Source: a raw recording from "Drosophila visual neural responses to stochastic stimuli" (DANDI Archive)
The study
The authors image motion-detection neurons in the optic lobe of living fruit flies by two-photon microscopy during visual stimulation. They alter ion channel expression in single cell types to ask how input timing relates to the speed tuning of the direction-selective cells T4 (light edges) and T5 (dark edges).

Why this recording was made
It is one of many, from one female fly with RNAi against the calcium channel cacophony in the amacrine cell CT1, which inhibits T4. T4 and T5 express GCaMP6f, brighter when calcium rises. Left panel: fluorescence, fixed contrast. Right panel: dF/F against each pixel's 25th percentile in this clip, black -32.4%, white +552.6%, dim pixels damped. The clip covers 0 to 59.69 s in 195 frames (about 0.31 s each), raw frames 1-780 of 12762, four averaged per frame, 1 px smoothing, enlarged 2x. Times assume 13 Hz; the series header says 3 Hz, taken to be an error. The session included sine-wave gratings, but what was shown here, and when, is not stored. Horizontal stripes or uniform flicker are probably stray light. Stored frames appear motion-corrected, so margins and jumps may remain; bleaching is uncorrected. Scale and orientation are unknown. The clip was not chosen for its content and may be uneventful.

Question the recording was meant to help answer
How do T4 and T5 respond to visual motion when this channel is targeted in CT1?

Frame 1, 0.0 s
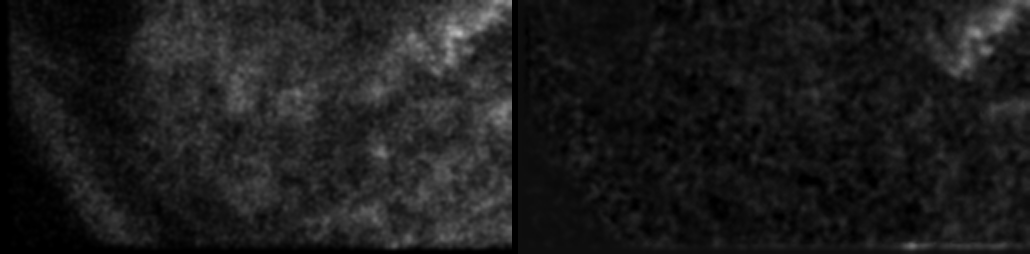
T4 and T5 neurons, the fly's first strongly direction-selective cells, fill this piece of optic lobe with GCaMP6f. T4 dendrites collect light-edge signals in the medulla and T5 dendrites dark-edge signals in the lobula. Each cell compares inputs from neighbouring points in the eye that arrive with different delays, and its axon ends in one of four lobula plate layers, sorted by preferred direction. The broad, mottled signal fits densely packed neurites too fine to separate, but I cannot firmly say which neuropil this is.

CT1, a wide-field GABAergic amacrine cell, contacts these dendrites in nearly independent column-sized compartments and supplies delayed inhibition. Cacophony is the Cav2-type channel that drives transmitter release at fly synapses, so its knockdown should weaken or retime CT1's inhibition and perhaps shift T4's speed tuning. This single fly cannot show that without a control.

At present most of the neuropil sits near its resting calcium. The exception is a compact patch of neurites at one edge of the field, well above its own baseline, with a fainter one nearby. Such local calcium suggests that a subset of T4/T5 processes is active, probably driven by part of the visual field, though spontaneous activity or tissue movement could also explain it.

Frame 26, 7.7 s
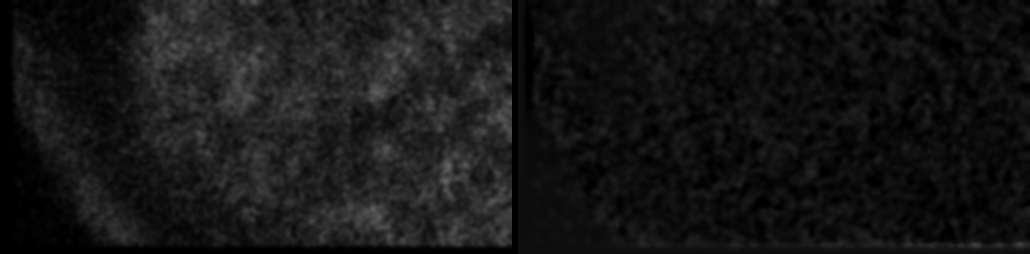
The active subset of T4/T5 processes has returned to baseline, and the neuropil now rests. The calcium patch at the edge of the field was almost gone by 1.2 s, leaving only faint traces around it, and nothing comparable shows in the sampled frames up to 7.7 s. GCaMP6f usually fades within a few hundred milliseconds to about a second once calcium entry stops, so this fits a brief drive ending while pumps and exchangers clear calcium. The start of the response precedes the clip. The surrounding mottled neuropil stays recognisable, which weakens a large tissue shift as the cause but does not exclude a brief movement.

T4 and T5 are known to respond weakly without motion in their preferred direction, so the quiet probably means little effective motion reached these cells. Knockdown in CT1 causes no obvious ongoing bursts here, but a steadily raised calcium level would be hidden in dF/F.

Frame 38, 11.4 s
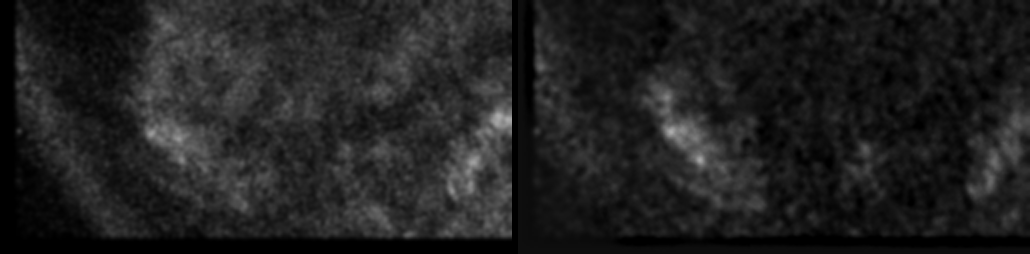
T4/T5 processes have left rest, and activity has passed from one subset to another. Between 8.3 and 8.9 s calcium rose in small, separate patches. The strongest, deep in the neuropil, grew into an elongated group and, with a smaller neighbour, stayed high until about 10.8 s. That outlasts GCaMP6f's usual decay, so calcium entry was probably sustained or repeated rather than a single pulse. A weaker patch near the outer border faded by about 10.2 s.

By 11.4 s a different band along that border had switched on within about 0.6 s, while the smaller deep patch faded and the larger one weakened but stayed active. The bands recall layers of differently tuned axon terminals, so a change in motion direction could explain the handover. A stimulus reaching another part of the visual field could too, and without stimulus timing I cannot choose. Tissue movement alone is unlikely, because the surrounding neuropil stays in place. These cells clearly still respond, but what CT1's knockdown contributes cannot be read from this.

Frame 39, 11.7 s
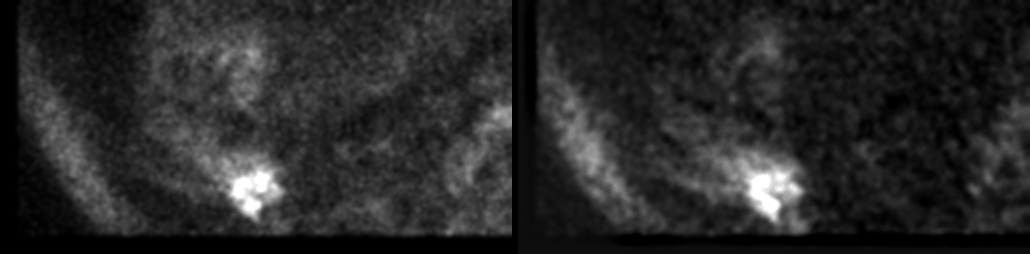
Strong calcium entry has jumped to a new subset of T4/T5 processes along the same border band. Within one 0.3 s step, the segment active at 11.4 s fell close to its baseline while a compact cluster farther along it rose from faint signal to the top of the dF/F scale, so its true peak may be clipped. The outer strip, separated from the band by a dark gap, also brightened along much of its length, a small arc inside the neuropil rose weakly, and the deep group faded further.

T4/T5 processes are known to be arranged retinotopically, so a shift along one band fits motion reaching a neighbouring part of the visual field better than a switch between direction-tuned layers, though one step does not prove a travelling response. The outer strip may hold another compartment of these cells, perhaps dendrites. Tissue movement alone is unlikely, because the fading deep group keeps its place. The strong response could reflect weakened CT1 inhibition, but ordinary preferred-direction drive would explain it equally well.

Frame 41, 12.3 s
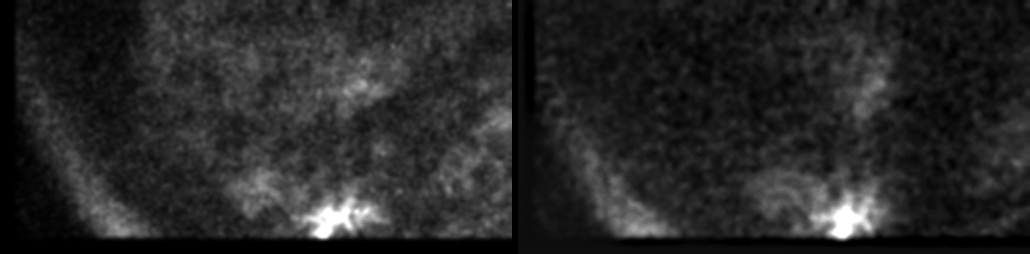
The response is now travelling through the T4/T5 processes, with calcium entry passing from one group of neurites to its neighbour. At 12.0 s the cluster that peaked at 11.7 s was already weakening in place while an adjacent group farther along the border band switched on. By 12.3 s that second group is at the top of the dF/F scale and the first is a faint remnant. Because the two overlapped, this is a handover between processes rather than one patch of tissue sliding. The first group's fall over about 0.6 s fits GCaMP6f decay after its drive ended.

The deep arc also faded as a new patch rose beyond it, and the outer strip's activity moved toward its lower end, the upper part peaking at 11.7 s and the lower part at 12.0 s. These parallel shifts strengthen the retinotopic reading: a moving edge or bar probably crossed neighbouring columns and was mapped in several compartments at once. Five other flies of this series, three of them controls, show a sweep in the same direction at the same time after recording began, so the visual stimulus, not a spontaneous wave, almost certainly drives it. The sweep does not need the CT1 knockdown.

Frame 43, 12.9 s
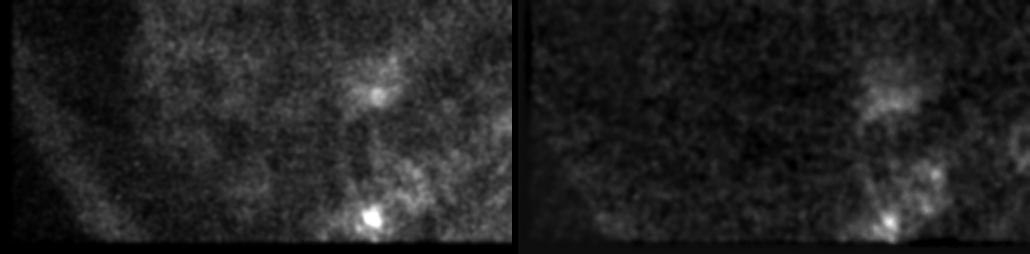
The travelling response has moved on through the T4/T5 processes and is weakening. At 12.6 s calcium peaked in neurites just beyond those that led at 12.3 s, while the earlier peak faded. By 12.9 s only a compact remnant of this second group stays strong, and weaker patches have risen farther along and inward, continuing the same direction. The deep patch brightened until 12.6 s, then dimmed and spread the same way, so the two regions still advance together, as expected if one moving stimulus drives matching retinotopic positions.

At 12.6 s a thin process reached from the border cluster toward the deep patch. It may be part of a neurite joining two compartments of the same cells, though the link is not continuous. The outer strip has fallen nearly to baseline, perhaps because its active columns now lie outside the field. The lower peak may mean weaker drive, or neurites leaving the imaging plane; neither reveals CT1's contribution.

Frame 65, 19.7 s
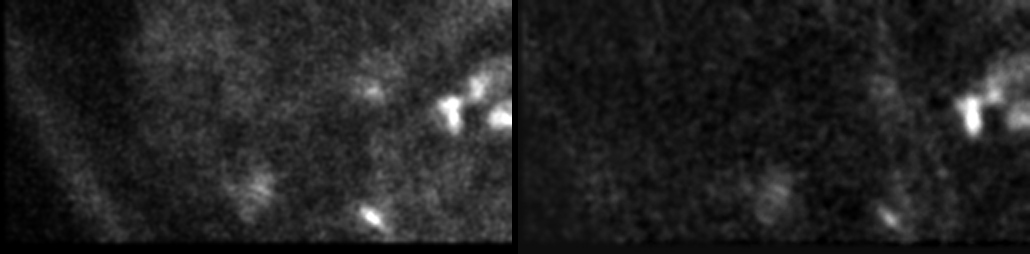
The travelling response has ended, and calcium entry persists or recurs in a few fixed T4/T5 processes. By 14.2 s most of the swept field was near baseline, but the compact border process left at 12.9 s never came to rest, staying roughly 60 to 230% above it. A thin process on the margin facing the dark gap was active from 13.5 s, strongest at 14.8 s, and faded by about 16 s.

From 15.7 s a branched neurite took up calcium strongly. It had dimmed to about 160% at 17.5 s, then reached the top of the dF/F scale at 17.8 s and is still there at 19.7 s, with the same shape each time. That points to renewed, then sustained, calcium entry into one cell or a few tightly grouped cells, perhaps an axon terminal. By 19.7 s neighbouring processes and a separate round patch had joined, so drive is widening.

A standing or repeated pattern over these columns could explain such persistence. Excess excitability from weakened CT1 inhibition is possible, but a control fly of this series also keeps a group of processes active for about four seconds.

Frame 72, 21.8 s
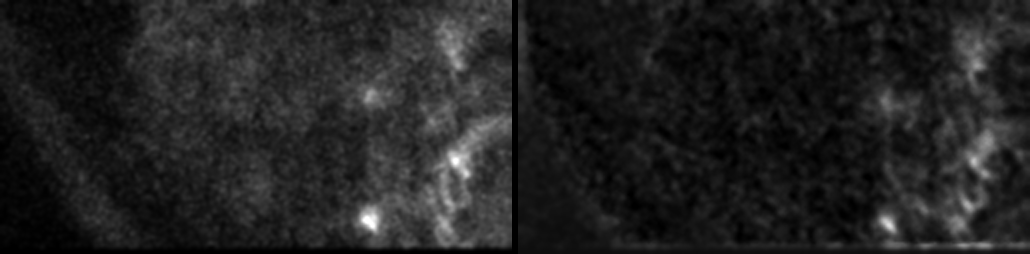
Drive to the branched neurite has ended, and calcium entry is starting in other T4/T5 processes nearby. The neurite held near the top of the dF/F scale until 20.6 s, then dimmed in place, keeping its shape, and had almost gone by 21.5 s. The round patch peaked at 20.0 s, when the compact border process and a thin process rising from it also flared, and fell back sooner; the neighbouring processes were lost with the neurite. The widening drive noted at 19.7 s therefore did not last. The neurite's fall over about a second suggests that input ended and a large calcium load was cleared.

At 21.5 s a differently shaped branched process rose beside the lost one. By 21.8 s it was brighter, with a separate patch beyond it and a beaded chain toward the compact border process. Weaker calcium across many processes fits a stimulus reaching new columns or differently tuned cells. The tissue shifts slightly sideways at 21.8 s, which may exaggerate fine detail, but the compact process holds its place. CT1's role remains unresolved.

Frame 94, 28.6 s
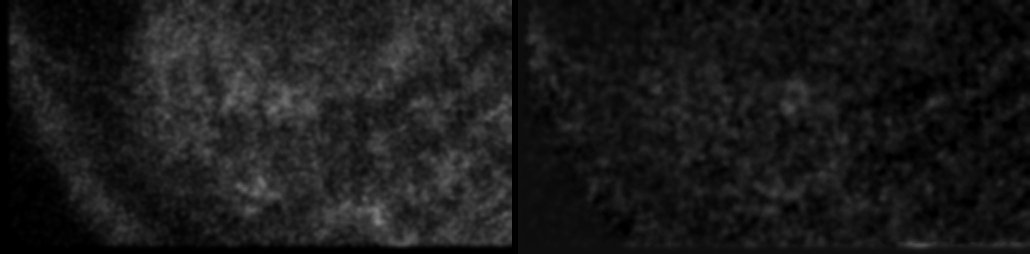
A second travelling response has crossed the T4/T5 terminals, and the neuropil has then gone quiet. At 23.1 to 23.4 s a long thin process lit up along the margin facing the dark gap. Calcium then rose in broad, moderate patches through the middle of the neuropil at 23.7 to 24.3 s, in a strong cluster at the lower border at 24.6 to 24.9 s, and on the far side by 25.2 s. This ordered passage of about two seconds runs in the same direction as the sweep near 12 s and fits motion crossing neighbouring columns. Five other flies of this series, controls included, show activity moving the same way at this time, so it is almost certainly visual and not peculiar to the knockdown.

Unlike the first sweep, this one left the outer strip near baseline. If the strip holds dendrites of only one of the two cell classes, this sweep may belong mainly to the other class, whose dendrites would lie outside the field. Contrast polarity could differ between the two stimuli, but that is a guess.

The branched far-side processes and the compact border process lost their signal by about 25.5 s. From then to 28.6 s only faint patches remain and the mottling matches the earlier rest, so this quiet reflects ended drive rather than loss of focus.

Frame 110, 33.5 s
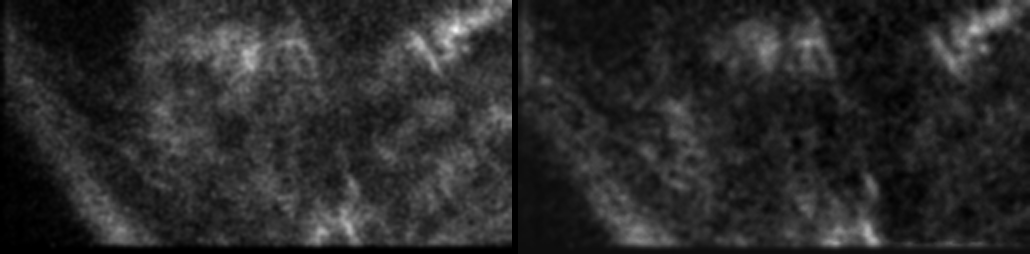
After several seconds near rest, T4/T5 processes have switched on in several separate places at once. A small group with a thin side process rose weakly at 29.2 to 29.5 s and was gone by 30.2 s, a brief input that recruited few cells. Activity then stayed sparse until 32.6 s, when a process at the lower corner of the field brightened.

By 33.5 s that process had faded, while calcium had risen in two adjacent patches, one arch-shaped, in a branched band on the side far from the strip, and in neurites at the lower border. These lower neurites were already visible at rest, so calcium entry explains their rise. The outer strip has also climbed, to about 140% along its lower half. The surrounding texture stays where it was, so tissue movement is an unlikely cause.

Near-simultaneous recruitment of distant groups fits a pattern that reaches several parts of the eye or several compartments at once. Other flies of this series, controls included, also begin to respond at this moment, which argues for visual drive and against a chance burst. The response shows excitable cells, not what CT1's knockdown changes.

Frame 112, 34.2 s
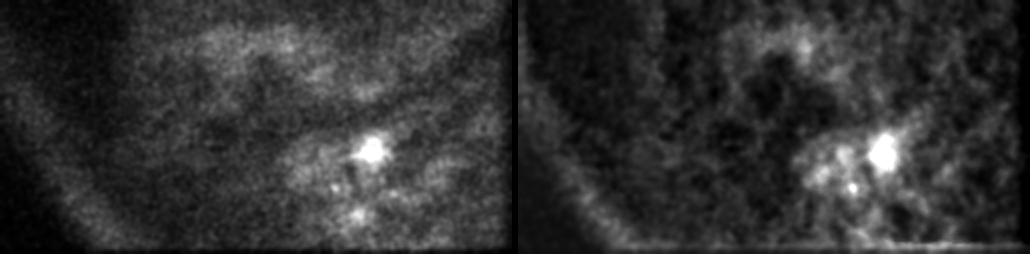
A compact group of T4/T5 processes has taken up a large calcium load, while the groups active at 33.5 s lose theirs. The group went from near baseline to over 500% within one 0.3 s step, with a branch on either side. The lower neurites and outer strip kept their places during that step, so this is calcium entry rather than tissue sliding into view. Such a fast, local rise suggests strong synchronous drive to one or a few neighbouring columns, probably a preferred-direction stimulus reaching them. The far-side band weakened at 33.8 s and was almost gone by 34.2 s.

By 34.2 s the core stays bright and diffuse neighbours have appeared on the side toward the strip. The tissue jumps sideways in this frame, opening a blank margin, but the core keeps its place within the neuropil once that jump is allowed for. The new neighbours are therefore more likely to be further processes starting to respond than a different plane, though some blur remains. Control flies of this series show equally abrupt responses at this time, so the burst does not require weakened CT1 inhibition.

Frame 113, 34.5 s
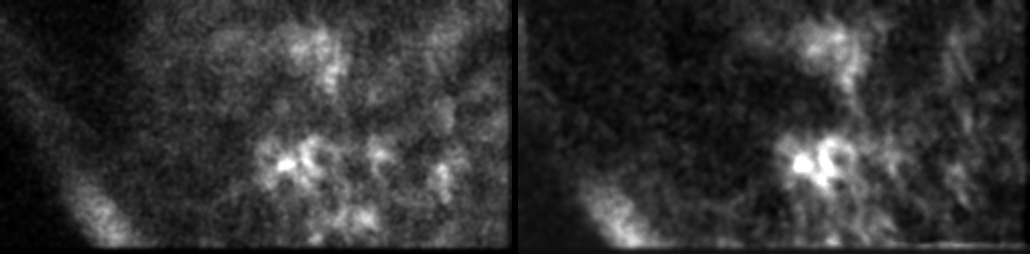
Strong calcium entry has passed from the compact core to neighbouring T4/T5 processes nearer the outer strip, and drive has widened again. Within one 0.3 s step the core fell from over 500% to about 220%, while a small patch and a looped neurite beside it reached the top of the dF/F scale. This looped group lies about where diffuse neighbours appeared at 34.2 s, so those were probably processes starting to respond.

Calcium also rose in a clump with a thin tail deeper in the neuropil and, to over 200%, at the lower end of the outer strip. One sliding tissue cannot explain such scattered changes, and the lower neurites roughly keep their place. The core's fall to less than half in 0.3 s is within what GCaMP6f can report once calcium entry stops, so no loss of focus is needed.

Joint recruitment fits a moving pattern reaching new columns mapped in several compartments. Other flies of this series, controls included, show a matching response at this time, so a chance burst is unlikely; CT1's contribution is unresolved.

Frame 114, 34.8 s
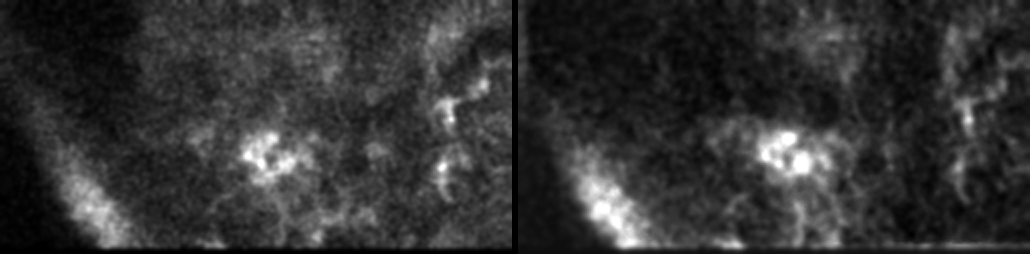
Calcium entry is advancing through neighbouring T4/T5 processes toward the outer strip, while the processes behind lose their drive. The small patch that peaked at 34.5 s stays at the top of the dF/F scale in the same place. The looped neurite on one side of it has faded to a remnant, and a beaded chain on its other side has risen from weak signal. With a fixed element between them, this is a handover rather than sliding tissue.

The outer strip has also brightened strongly, to about 400% in its lower half, and its active stretch has lengthened from the lower end. The clump deeper in the neuropil has dimmed in place at a pace that suits GCaMP6f decay. Linked changes in separate compartments suit a moving pattern crossing retinotopic columns.

A branched process at the far margin has meanwhile risen to about 330%. It is the neurite that was active from 15.7 to 20.6 s, with the same shape in the same place, so the same cell or few cells are being driven again. Its location behind the advance suggests a separate input. CT1's share remains unresolved.

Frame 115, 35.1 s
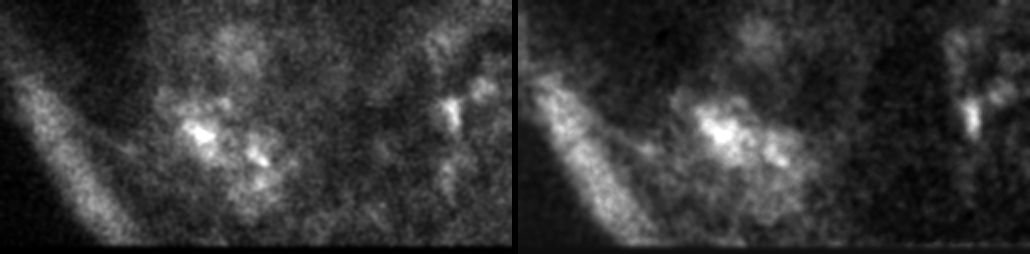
The travelling response has taken another step toward the outer strip, as new T4/T5 processes take up calcium and those behind lose their drive. A group beside the dark gap that was only weak at 34.8 s is now near the top of the dF/F scale, while the small patch that had held steady has faded and the beaded chain beside it survives as a dimmer remnant. The diffuse patch deeper in the neuropil has given way to a similar one displaced the same way.

In the outer strip, activity has spread up most of its length while its lower end has dimmed, the reverse of the shift toward the lower end at 12.3 s. Terminals and strip both now run opposite to the first sweep, so motion in the opposite direction probably drives this one. The far-margin process and the strip itself hold their places, which argues against sliding tissue. Other flies of this series, controls included, show the same reversal between these two times, so it comes from the stimulus and not from this fly's movement or from the knockdown. CT1's effect is still unresolved.

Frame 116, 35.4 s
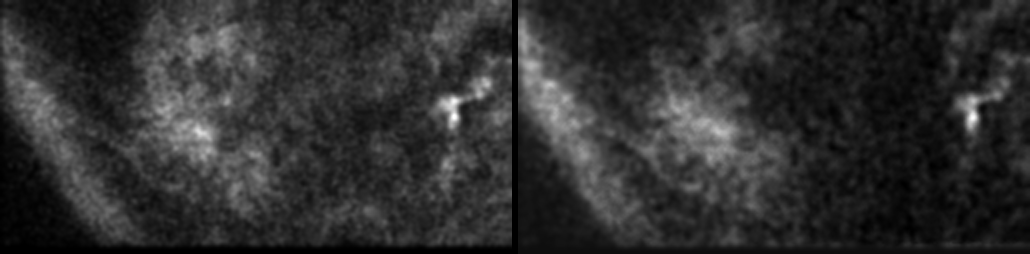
The travelling response is weakening and becoming diffuse as strong drive to the leading T4/T5 processes ends. The group that peaked at 35.1 s dims in nearly the same place, from over 500% to about 300%, and the beaded chain behind it has almost merged into the background. Low calcium now extends a little farther toward the outer strip, so the advance probably continues, but without a new strongly driven group. In the strip itself, the most active stretch has again moved toward the upper end while the lower part dims, which supports the direction inferred from the last step.

A loss of under half in 0.3 s is compatible with GCaMP6f decay after calcium entry stops, and the quiet parts of the neuropil keep their texture, so the dimming is probably physiological.

The far-margin branched process stays above 300% and now visibly joins its side branch, so sustained calcium entry there is likely. Its persistence while the sweep fades suggests separate drive. CT1's role remains unresolved.

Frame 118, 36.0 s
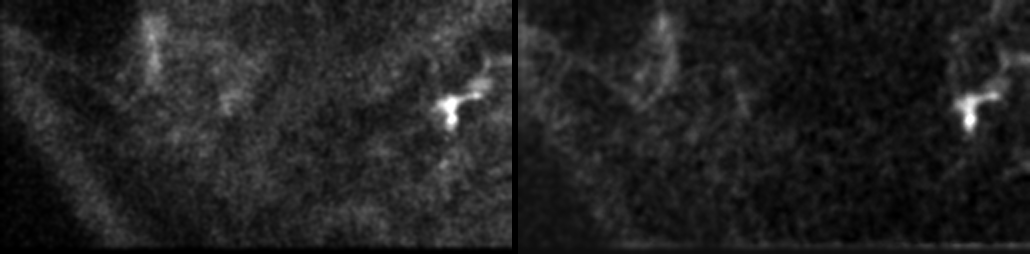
The travelling response has nearly ended, while the far-margin T4/T5 process is still being driven. The diffuse group loses most of its signal by 35.7 s and is close to baseline at 36.0 s, and the outer strip fades with it, its upper end last. That order fits motion whose last active columns lay toward that end, with pumps and exchangers then clearing calcium.

At 35.7 s a slender process rose beside the dark gap, beyond the fading group and toward the strip's upper end. It weakens by 36.0 s, when its hooked tip shows. Its place ahead of the advance suggests that it is the last step of the sweep, although its dF/F is modest.

The far-margin process instead climbs to about 450% and its side branch lengthens. Opposite trends in the two regions strengthen the case for separate drive, perhaps different columns or direction tuning. CT1's part remains unresolved.

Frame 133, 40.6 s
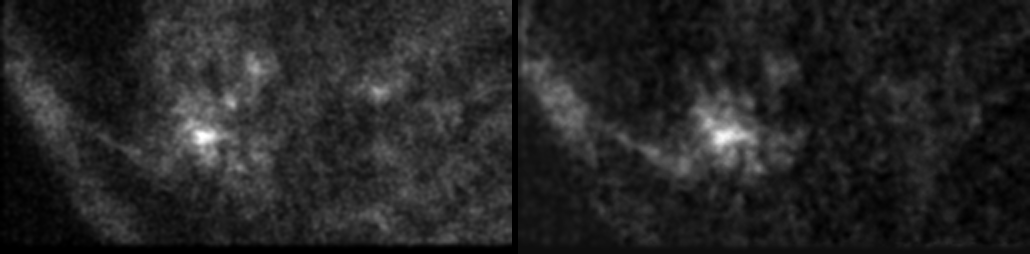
Drive has passed from the far-margin T4/T5 process to a group beside the dark gap, which builds up calcium slowly. The far-margin process stayed near the top of the dF/F scale through 38.2 s, joined by a chain of thin neighbours. By 39.1 s it had lost most of its signal, as expected once calcium is cleared.

The gap-side group lies where the travelling response peaked at 35.1 s, so the same processes are probably driven again. It rose as a faint ring by 38.2 s, became two lobes by 39.1 s and then brightened to about 400% at 40.6 s. This ramp of roughly three seconds, unlike the earlier jumps within 0.3 s, suggests slow motion, a standing pattern or gradual recruitment and summation of inputs.

The outer strip's upper stretch also rose, to about 150%, and at 40.6 s a thin process crosses the dark gap toward the core. It probably links two compartments of the same cells, a dendritic layer in the strip and terminals in the larger neuropil, strengthening that earlier idea. CT1's contribution remains unresolved.

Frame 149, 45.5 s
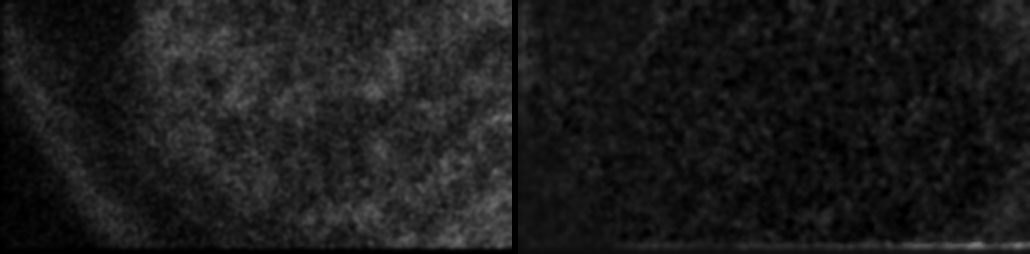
The gap-side T4/T5 group loses its drive gradually, gets one weaker renewal, and then the neuropil returns to rest. Its core dims from about 400% at 40.6 s to 150% at 43.4 s while staying in roughly the same place. That is much slower than GCaMP6f's own decay, so calcium entry was probably tapering rather than stopping at once. The core recovers modestly to about 200% at 43.7 s, is faint by 44.6 s and gone by 45.5 s, as expected if a weaker input arrived and ended.

The outer strip's upper stretch fades over the same period, which fits shared drive to two compartments. The thin process across the gap fades sooner, by 42.2 s, so the link I proposed is no stronger.

A compact process farther along responds weakly, at a little over 100%, from about 41 s to 44.3 s and is at rest by 45.5 s. The mottling then matches the earlier quiet periods, so this silence is a real return to low calcium. CT1's contribution remains unresolved.

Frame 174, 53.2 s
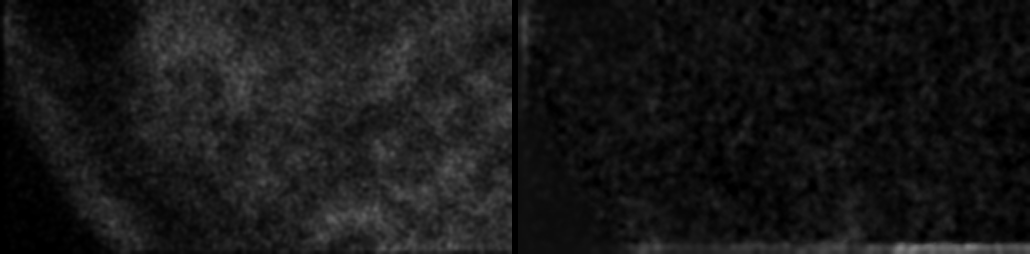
Another travelling response has crossed the T4/T5 terminals, and the field has then returned to rest. At 45.8 s calcium rose in a broad band on the side far from the outer strip. By 46.2 s that band held spots near 500%, and the activity then moved toward the dark gap, through the middle of the neuropil at 46.5 to 47.1 s and to the margin facing the gap by 47.7 s, weakening as it went. This passage of about two seconds runs the same way as the sweep near 35 s and opposite to those near 12 and 24 s, so motion reversed from the earlier direction is the likely cause. The outer strip stayed near baseline, as at 24 s, so the responding cells probably have their dendrites elsewhere. Five other flies of this series, controls included, show the same passage at this time, which argues for visual drive.

By 48.0 s only diffuse traces remain. Faint patches and a small round process follow at 49.2 s, then a thin oblique neurite near the lower corner from 49.5 to 51.4 s, in no clear travelling order. From 52.0 s the field is quiet, with the lower neurites still visible in raw fluorescence at 53.2 s. CT1's contribution remains unresolved.

